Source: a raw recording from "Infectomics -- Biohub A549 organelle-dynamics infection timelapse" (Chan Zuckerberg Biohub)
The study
Live A549 human lung adenocarcinoma cells carrying fluorescent reporters were imaged in 3D over time on the Mantis label-free and light-sheet microscope. One well was left uninfected (B2), one received dengue virus at MOI 5 (B3) and one Zika virus at MOI 5 (B4), with 81 fields per well.

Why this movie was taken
It is one of the uninfected control fields (no virus or vehicle added), collected for comparison with the infected wells; it was not chosen for what it shows and may be uneventful. Left panel: fluorescence, green = CAAX-mScarlet (plasma membrane), magenta = H2B-IFP (nucleus). Right panel: label-free phase of the same field, one plane. 0.260 µm per pixel; 11 frames, 120 min apart, from 5 h to 25 h after the other wells were infected (taking the archive's 'hours post perturbation' as the first frame). Fluorescence is a projection that may not span the cells' whole depth, shown with gamma 0.7 and fixed contrast; the brightest parts can saturate. Bleaching, drift and focus are not corrected. Fields of one well can overlap.

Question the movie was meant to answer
How do the shape, position, number, membranes and nuclei of uninfected A549 cells behave over this 20 h period, as a baseline for the infected wells?

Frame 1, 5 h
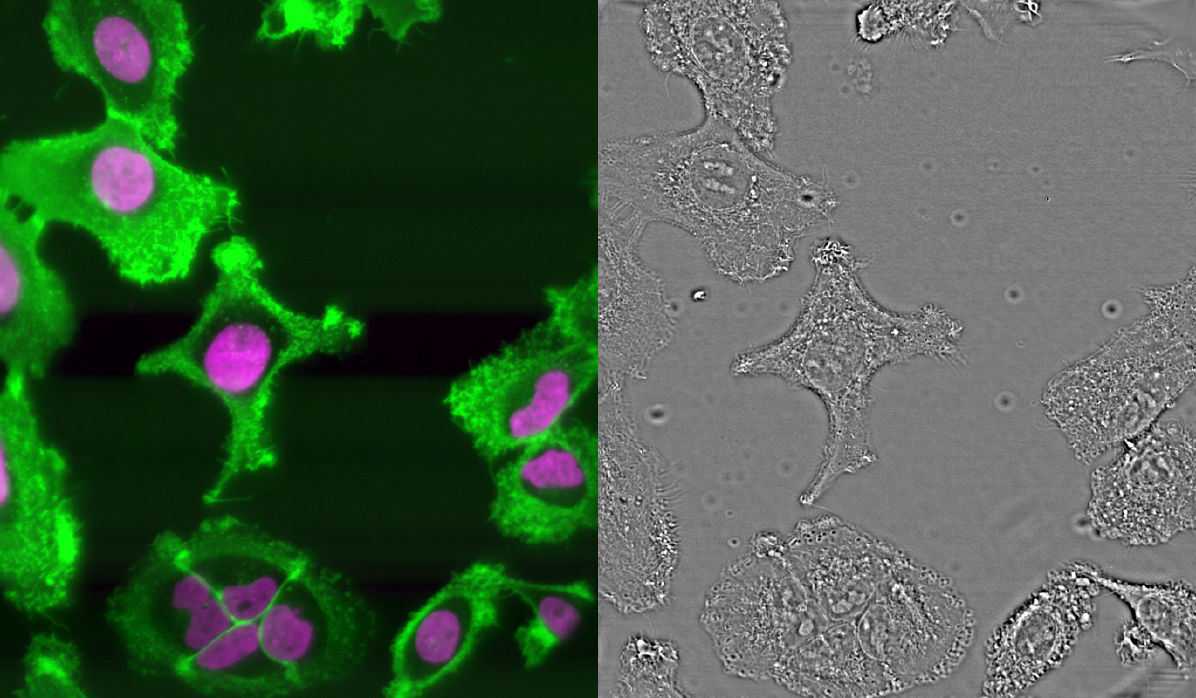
A549 cells are lung adenocarcinoma cells of alveolar epithelial origin. When sparse, they crawl on actin-driven protrusions; when they meet, they adhere into small epithelial islands, and they normally divide about once a day. Prenylated CAAX-mScarlet marks the plasma membrane and its folds, H2B-IFP marks chromatin, and phase reports differences in optical density, including nucleoli and granular cytoplasm. This uninfected field should show how much movement, reshaping and division occurs without virus over 20 h.

At 5 h the cells are attached, spread and apparently in interphase: chromatin fills smooth-edged nuclei, nucleoli are visible in phase, and no complete nucleus shows condensed mitotic chromosomes. The central cell is pulled into four arms, with membrane piled up at two tips, probably as ruffles, and a thin tail that may be a trailing attachment. This suggests competing protrusions without one settled front. Its upper neighbour carries dense short membrane projections and fine filopodia-like spikes facing the gap between them.

Below, a compact island holds four nuclei separated by bright membrane seams, where apposed membranes seen edge-on add their signal. Its cells probably share an ancestor, though aggregation could give the same arrangement. Their indented nuclei could reflect crowding or this cancer line's nuclear irregularity. Ample open substrate leaves room for migration.

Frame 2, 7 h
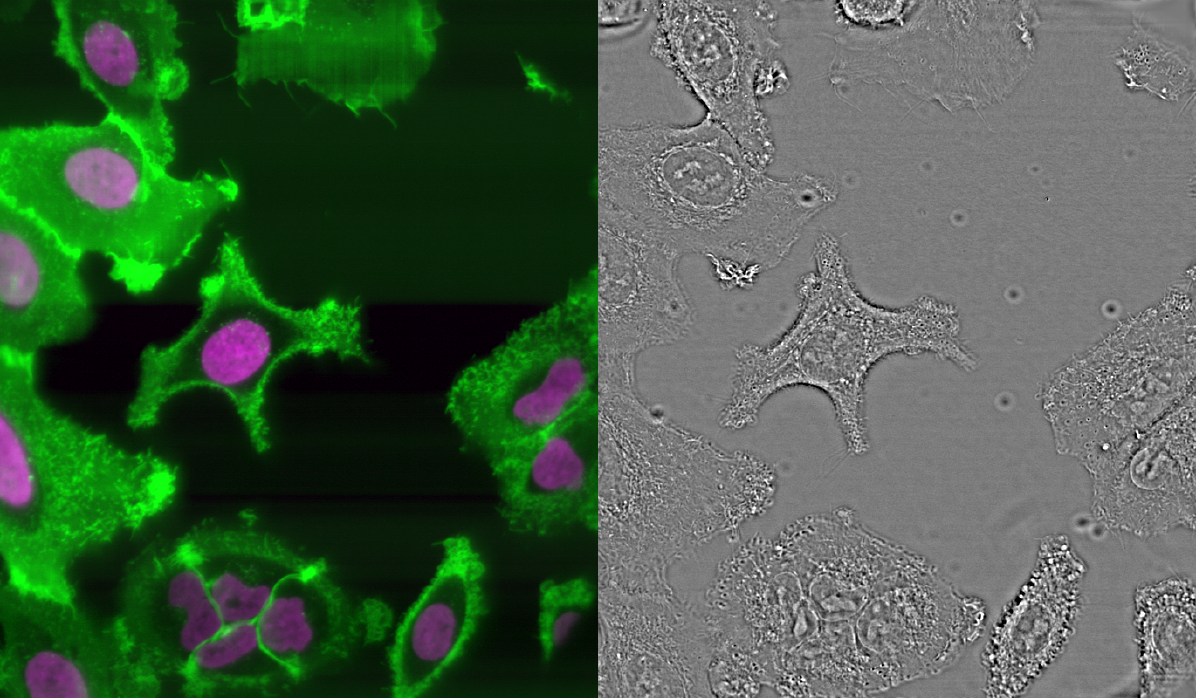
Over these two hours the uninfected cells mainly remodel their protrusions. The central cell pulls in its thin tail, which fits the trailing attachment proposed earlier, while its left arm lengthens and its right arm broadens into a spiky pad. Its nucleus barely shifts, so it is still pulled several ways without polarising. The smooth, concave edges between arms suggest actomyosin tension strung between adhesions at the tips.

The cell to its lower left drives a broad protrusion with a ruffled tip into open substrate, probably through Arp2/3-driven actin assembly. The upper neighbour loses most of the short projections on its lower lobe and gathers membrane into one dense, folded ruffle, perhaps where its edge is folding back. At the top, a wide, thin lamella has spread into view.

Contacts differ in stability: the elongated cell near the bottom has lost the strand joining it to its neighbour, while the four-nucleus island holds together as its seams bend. No mitotic chromatin is visible.

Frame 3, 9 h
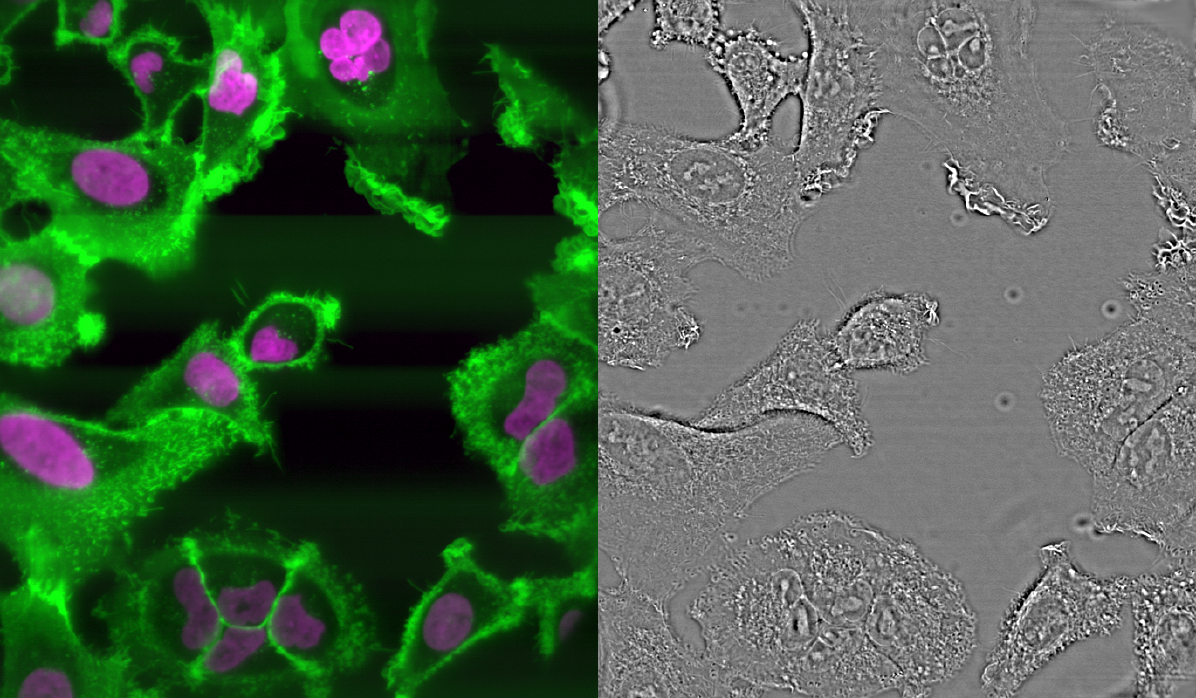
The central cell has very probably divided between frames. Where one four-armed cell stood, two touching cells now lie, each with a smaller nucleus; together the two nuclei carry about as much H2B as the one before, allowing for the general dimming, and a faint H2B strand already runs between them. That points to chromatin not fully separated at anaphase, and tension along it may help notch the compact cell's nucleus, although early G1 reassembly could also do so. Mitosis in cultured cells usually takes about an hour, so rounding and cleavage could fall unseen in this gap. One presumed daughter has respread, while the other remains compact and is edged with fine spikes.

The cell above the upper neighbour has probably divided too: two small-nucleus cells with adjoining corners replace its single larger nucleus, though entry is possible. A bright-nucleus cell lies beside them.

The lower-left cell has moved forward, its nucleus following the protrusion, and now meets the presumed sister pair along a bright edge. At the top, the large cell's lamella now carries a folded ruffle, and its multilobed nucleus has come into view, perhaps a legacy of faulty mitosis.

The elongated lower cell has rejoined its neighbour, so that separation was temporary; the four-nucleus island holds.

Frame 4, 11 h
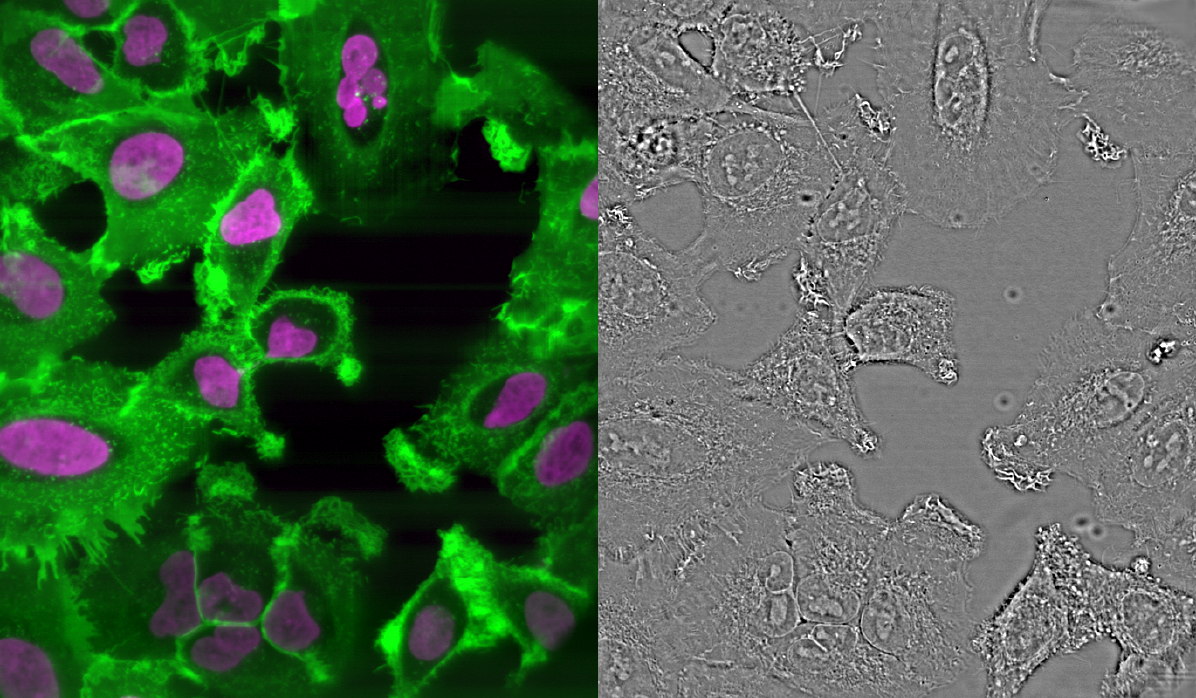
The cells bordering the open substrate are now pushing into it, and one has truly migrated. The cell with the bright nucleus near the top has travelled about 35 µm, roughly two nuclear lengths, toward the presumed sister pair, led by a thick ruffle that reaches them. Thin strands and a ruffled remnant lie along the path behind it, probably retraction fibres drawn out as its rear adhesions let go.

The four-nucleus island keeps its seams, but its rounded margin has broken into two ruffled lobes facing the gap, as if cells at its free edge have switched on local Rac-driven actin assembly. The right-hand pair extends a similar front.

The presumed sisters stay joined through a spiky contact, and the H2B strand between their nuclei is now plain: it runs about 10 µm and both nuclei draw out toward it, as a chromatin bridge under tension would make them. The compact cell has broadened and shifted its ruffle to another corner, yet its nucleus remains notched, so pull from the bridge explains that shape better than early G1 reassembly.

The large cell at the top has lost its folded ruffle, and its nuclear lobes now line up in a row with small chromatin bodies beside them, possibly micronuclei. No mitotic chromatin is visible.

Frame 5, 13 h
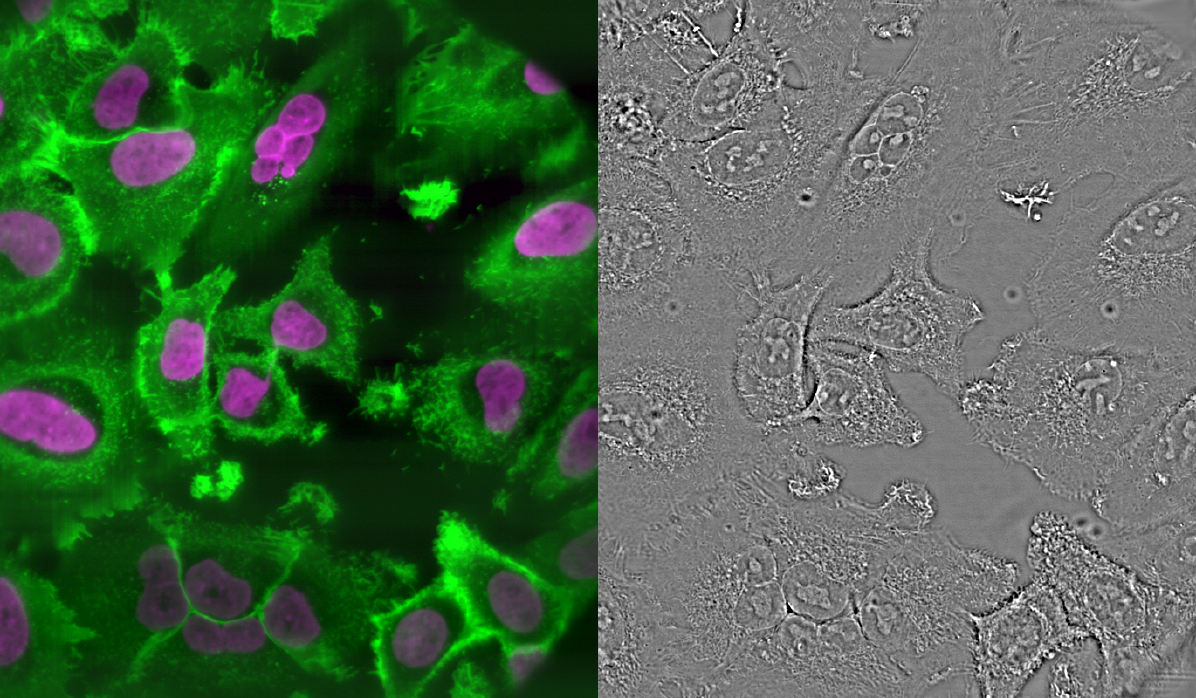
The chromatin bridge between the presumed sisters persists as the cells pull apart. Both nuclei taper toward one thin H2B strand crossing the cell contact, as at 11 h, and their centres now lie about 22 µm apart. Chromatin that failed to separate fully at anaphase would produce this, and a link lasting at least four hours further strengthens the case for division. In other human cells such bridges delay the final cut of cytokinesis [PMC8699595]; whether these two have completed it cannot be seen. The cells spread anyway, the formerly compact one into several arms.

The migrating cell has travelled about 38 µm more, past its path's end, and now lies flank to flank with the pair.

Thin lamellae have advanced from several sides, shrinking the open substrate. Phase shows their edges clearly while CAAX signal there is faint, so the isolated bright ruffles are folds on lamellae, not detached pieces. The large top cell has moved its nucleus toward the gap, its lobes now plainly bounded, with CAAX vesicles clustered beside them. The four-nucleus island keeps its seams, and no mitotic chromatin is visible.

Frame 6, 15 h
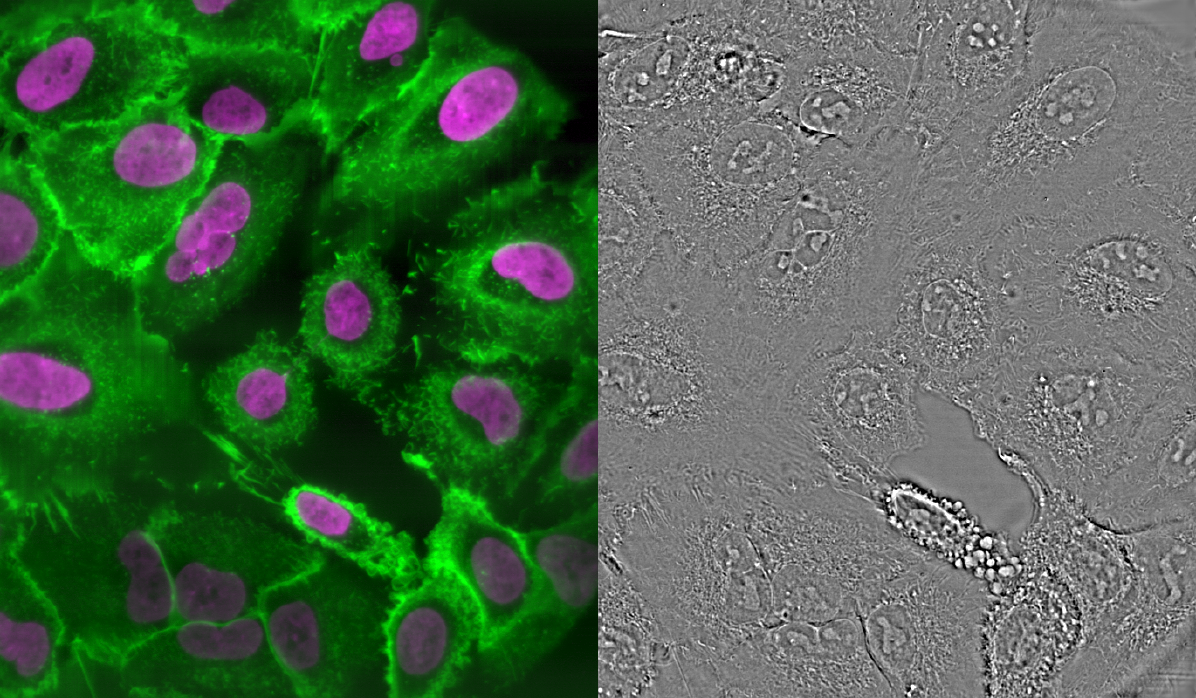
The chromatin bridge between the presumed sisters has stretched without breaking. Their nuclei have moved from about 22 to 31 µm apart and rounded up, and the H2B strand between them now spans some 14 µm, thinner and dimmer than at 13 h but still continuous, as if bridge chromatin were being drawn out. The lower nucleus keeps a short spike at the strand's base. Both cells have exchanged pointed arms for broad, even spreading, so the bridge does not stop them from moving apart.

The migrating cell has left their flank. The compact cell beyond them, above the right-hand pair, is very probably the same one: strands like retraction fibres trail back toward its old place. That is roughly 56 µm in two hours, quick for an epithelial cell. Phase shows round, bleb-like swellings at its far end, suggesting high cortical contractility; early death is an alternative, though its chromatin is smooth and unfragmented.

The multilobed cell has moved into the vacated area with its lobes intact. Lamellae have covered most of the open substrate, leaving one small pocket, and the isolated ruffles have gone. The four-nucleus island persists with its seams reshaped.

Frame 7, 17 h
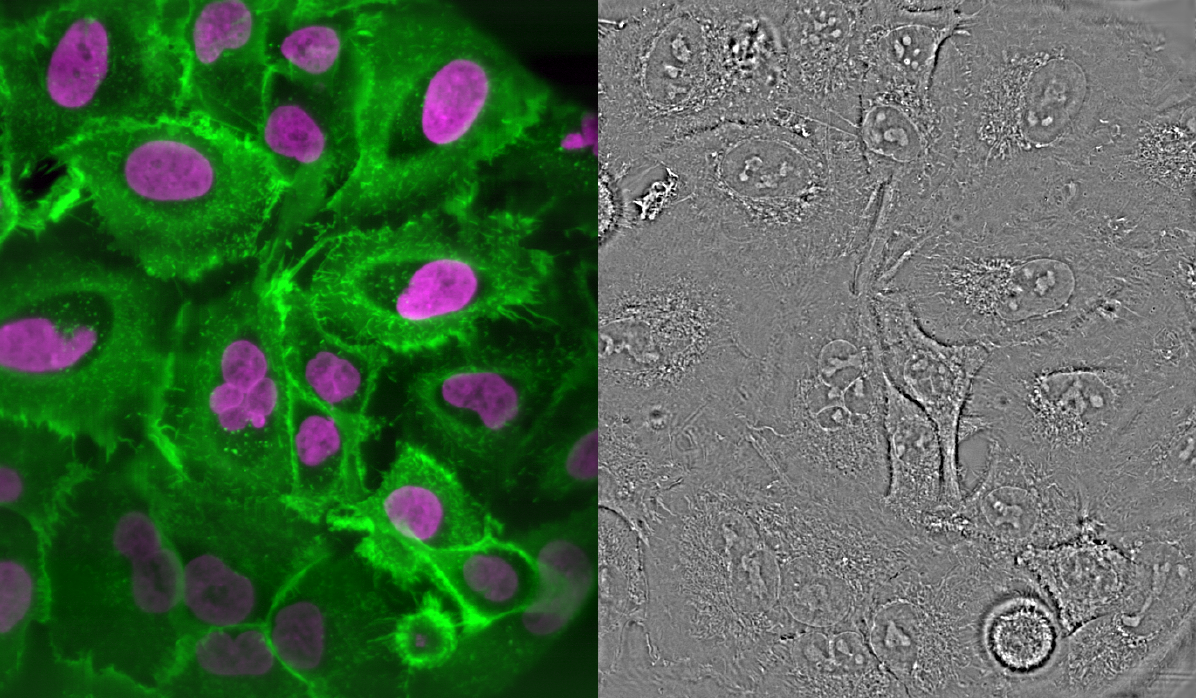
The two presumed sisters are being squeezed as larger neighbours close in. The multilobed cell has moved its nucleus about 40 µm down to their flank, and the cell on their other side has moved its nucleus some 26 µm toward them, leaving thin, probably trailing, fibres behind. The sisters have lost their broad skirts and become narrow, with phase-dense margins and straight membrane seams, so they are probably thicker and under tension. Their nuclei have been brought from about 31 to 17 µm apart. Both carry small H2B points facing each other across a gap of a few micrometres, so the bridge has probably slackened into this short space; at this distance a break cannot be excluded.

The blebbed migrating cell has probably respread beside the right-hand pair, as the flattened cell with the brighter nucleus. If so, its swellings were reversible contractility, and early death looks unlikely.

The lower member of that pair has rounded into a ball. Mitotic rounding is possible, but so is death: H2B is almost absent there, perhaps because the chromatin sits above the projected depth.

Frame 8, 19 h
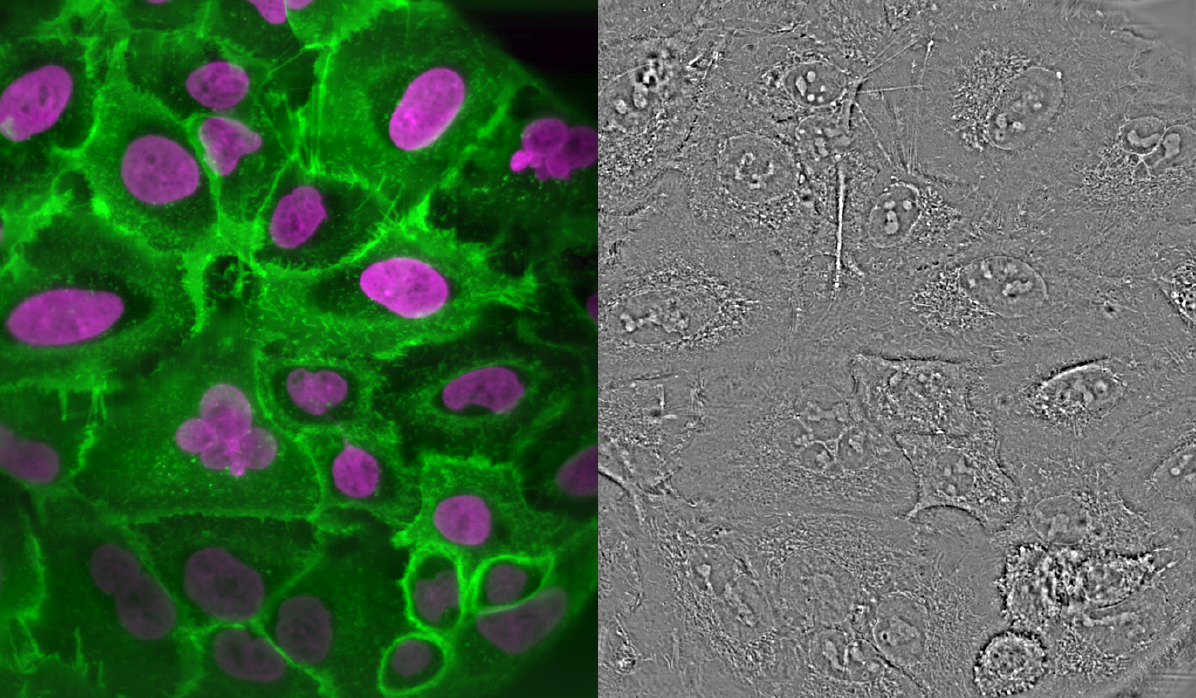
The presumed sisters have relaxed and broadened, so their squeezing was reversible, and the chromatin bridge has survived it. An H2B strand runs continuously between the two nuclei, which have moved back apart to about 24 µm; the lower nucleus tapers into it. It passes the membrane seam between the cells, so they look separate in outline while chromatin still spans the contact.

The rounded cell has probably divided, making its death the weaker explanation. Three compact cells with small, dim nuclei now stand where two stood, and the lowest is still round, as expected of a daughter that has not respread. One nucleus is notched and the others smoother. Which are daughters is unclear, because the rounded cell's neighbour also shows a smaller nucleus than before and could have divided instead or as well. Any division fell between frames.

Above the sisters, cells slide into the sheet's centre. One nucleus has probably advanced about 21 µm, with taut fibres stretching behind its cell; another nearby has become angular, suggesting compression or pulling by neighbours. A small membrane-strewn opening has formed at their junction, while the upper-left gap has closed.

A second multilobed nucleus has come fully into view at the upper right, so this abnormality belongs in the uninfected baseline.

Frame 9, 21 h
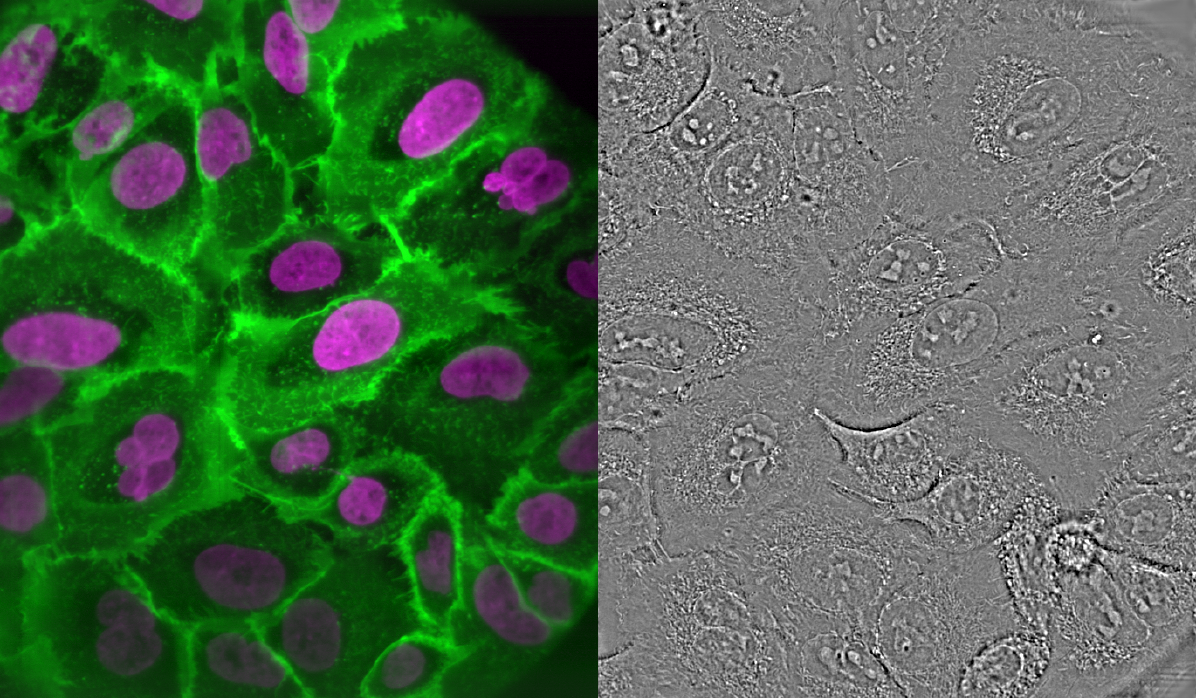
The cells are exchanging neighbours without losing their sheet-like contact. The membrane-strewn opening has closed, sealed probably by lamellae from the cells around it, while slim, strand-crossed gaps appear higher up. The taut fibres behind the central cell have gone as its nucleus advances another 13 µm, and the bright-nucleus cell shifts about 18 µm toward the presumed sisters. Above, no nucleus remains sharply angular, so that deformation was probably mechanical and reversible, though the nuclei there have rearranged too much for certain tracking.

The multilobed cell reverses, carrying its nucleus about 21 µm away from the sisters. They pull in with concave, phase-dense edges and trailing points. The chromatin bridge still joins them: a thin H2B strand leaves the lower nucleus, crosses the bright membrane seam and reaches the upper, now lobed, nucleus. It has therefore outlasted repeated squeezing and stretching.

The compact cell that was still round at 19 h is flattening into an oval, as expected after mitosis, while the one above it stays narrow. A round, phase-dense body beside the narrow cell lacks clear H2B: perhaps a rounded cell with its chromatin outside the projected depth, a large bleb or a fragment of a dying cell.

